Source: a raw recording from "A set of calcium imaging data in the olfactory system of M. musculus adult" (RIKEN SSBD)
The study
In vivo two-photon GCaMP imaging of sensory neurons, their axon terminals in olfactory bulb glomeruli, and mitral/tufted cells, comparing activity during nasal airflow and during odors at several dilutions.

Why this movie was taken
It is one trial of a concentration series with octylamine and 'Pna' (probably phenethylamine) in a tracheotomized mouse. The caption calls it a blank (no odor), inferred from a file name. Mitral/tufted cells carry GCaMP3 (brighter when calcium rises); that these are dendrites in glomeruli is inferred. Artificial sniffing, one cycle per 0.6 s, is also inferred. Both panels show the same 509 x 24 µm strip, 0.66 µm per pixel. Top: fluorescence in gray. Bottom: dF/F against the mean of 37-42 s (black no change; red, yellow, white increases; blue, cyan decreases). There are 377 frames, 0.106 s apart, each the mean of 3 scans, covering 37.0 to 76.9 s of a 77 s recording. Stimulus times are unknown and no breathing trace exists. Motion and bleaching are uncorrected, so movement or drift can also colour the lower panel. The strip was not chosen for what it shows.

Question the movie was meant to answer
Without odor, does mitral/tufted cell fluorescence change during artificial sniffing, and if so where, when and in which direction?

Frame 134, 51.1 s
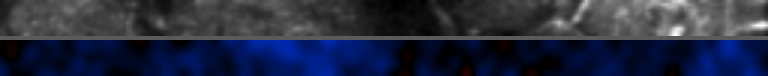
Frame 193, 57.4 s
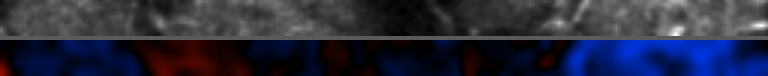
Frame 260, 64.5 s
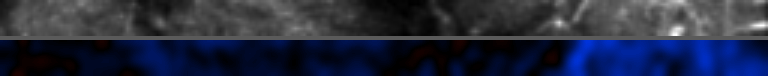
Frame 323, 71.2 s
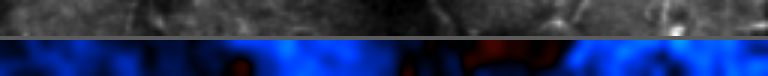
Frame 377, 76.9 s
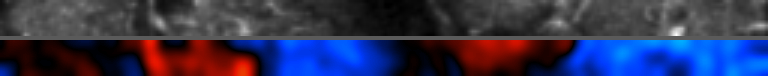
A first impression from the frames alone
When the sniff rhythm stops, tufts fall far below their own sniff troughs and stay there. Seen: after about 70.0 s the 0.6 s cycle ends. Signal sinks to about 40% (gap-side) and 36% (brightest) below reference, although the earlier swings were only about 25% and 18% peak to trough. It stays flat to the end, and the kymograph through the brightest patch shows one step into a uniform low state. Inference: rhythmic airflow sustains a tonic calcium level between sniffs, so the 'resting' baseline used for dF/F is largely airflow-driven. That would hide suppression and compress odor responses measured against it. Slow GCaMP3 decay summing across sniffs could explain part of it.

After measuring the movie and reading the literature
Without sniffs, glomeruli fall to a lower floor
When the artificial sniff rhythm ends, some odor-processing units in one mouse's olfactory bulb dim within about a second to a flat floor below their between-sniff level, most simply because each sniff arrives before the last one's signal has cleared, while neighbouring units slowly brighten.

In a mouse breathing through its trachea, air is apparently drawn through the nose every 0.6 s. At about 70 s the rhythm ends and two stretches of glomerular dendrite go dark. The observation is correct: in the blank the gap-side tuft settles at -24% and the brightest patch at -26%, against sniff troughs of -15% and -13.5%. The reader's 40% and 36% come from the gray panel, whose black level hides part of the signal; true depth is unknown.

It looks like part of the protocol. The gap-side tuft falls at about 70 s in five of five trials, the brightest patch in two of five. Lateral shift is at most 0.1 µm. The strip does not dim as a whole: in the blank the left patch dips then rises, while mid-left and dark patches brighten over seconds. Release from airflow-driven inhibition would fit the rises, but some axial shift is not excluded.

Why is the floor below the troughs? The reader proposed that airflow sustains a tonic level. A simpler account fits: the signal decays with a time constant near 0.3 s, so each sniff interrupts the fall from the last. Pulses plus that decay fit all seven traces without tonic drive. This test is weak, however: on simulated traces it usually missed a real tonic share of 0.3 or even 0.6. Fixed-share fits to the data do reject 0.6 in five of seven traces, and 0.4 in the blank bright patch, but two gap-side traces prefer 0.2. So the dF/F baseline here is largely sniff-driven, probably mostly by summation, with a minor tonic part possible.

The best control is in other trials. In three of three Pna trials the bright patch responds to odor, then loses most of its ripple and stays low while sniffing continues. When the rhythm stops its mean moves by 0.011 or less, while the gap-side tuft falls 0.20-0.23. A common optical step should have moved both. It is imperfect: the patch's right edge still falls 0.07-0.08. Nor is it a general rule: the gap-side tuft, also odor-driven, recovers within seconds after Pna. An indicator at its dim limit could also make inhibition and silence look alike.

The general fact is known: in rats with deodorized airflow off, three quarters of air-sensitive mitral cells were silent (PMC3027679). The probable source, Iwata 2017, was not readable and may show the stop. Untested: that airflow truly stops at 70 s, and that the drive is mechanical rather than trace odor. Needed: an airflow record, a calcium-insensitive reference, several sniff periods, more glomeruli and mice.

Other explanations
1. Tonic airflow-sustained calcium between sniffs (first reader). For: baseline exceeds the undriven floor; two gap-side traces prefer a share of 0.2; low power of the test. Against: large shares fit badly in most traces. About 0.25 that it is the major part; a minor part is quite possible.

2. Axial focus shift or brain movement when the pump stops. For: focus can change sign by place, new structures brighten at the stop, the Pna bright patch is not perfectly still. Against: no lateral shift, exponential decay and flat floor, bright-patch mean unmoved in 3 of 3 Pna trials. About 0.07 for the falls; about 0.2 for part of the slow rises.

3. Active inhibition below rest after the stop. Cannot be separated if GCaMP3 is near its dim limit at the floor. About 0.08.

4. Haemodynamics. Too fast for most of the fall; could contribute to the slow rises.

5. Bleaching. Slope before 55 s is only -0.003 to -0.006/s. <0.01.

6. Display or splice artefact. Gray and dF/F agree, no duplicate frames, other regions rise. <0.01.

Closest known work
Nearest: PMC3027679 (opened). Rats, double cannulation, deodorized airflow OFF vs ON. 12 of 45 mitral cells were air-sensitive; 75% of those were silent with airflow OFF, and most became rhythm-locked with it ON. Same: airflow itself supplies the baseline activity of a subset. Left as new here: the glomerular calcium floor in mouse and its decay, slow rises in neighbours, and the post-odor level matching the no-sniff level in one patch.

PMC6597857 (opened): mouse, artificial inhalation, GCaMP6f; clean air excites 9.5% of superficial tufted cells and no mitral cells, and suppresses 21/231 and 2/89. Differs: 0.25 Hz, no airflow stop in the passages read.

PMC7378796 (opened): sniff-locking in mouse bulb; cites Iwata 2017 for sniff-locked population calcium signals. No airflow stop in the passages read.

PMC8059884 (opened): inhalation, probably of clean air, can lower glomerular glutamate; suppression may reflect loss of excitatory drive. Differs: glutamate sensor.

PMC3166066 (opened), contrary: nerve block does not lower rat bulb spontaneous firing. It cites tracheotomy work in which respiratory modulation persisted, and Philpot 1997 (not opened) for attenuation after naris closure.

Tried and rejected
- 40%/36% depths: belong to the offset-clipped gray display.
- Lateral motion: none.
- Octylamine single-exponential fits (tau 0.9-1.1 s): started from the wrong peak; the full model gives 0.20-0.26 s.
- BIC as proof of no tonic drive: failed its positive control, so replaced by fixed-share fits.
- General rule that post-odor level equals no-sniff level: fails for the gap-side tuft.
- Pixel-pattern match between trials: uninformative, correlations 0.02-0.90; within-trial post-odor versus no-sniff is 0.90-0.97.
- Colour decoding: the cyan-end assumption changes the floor by <0.004.

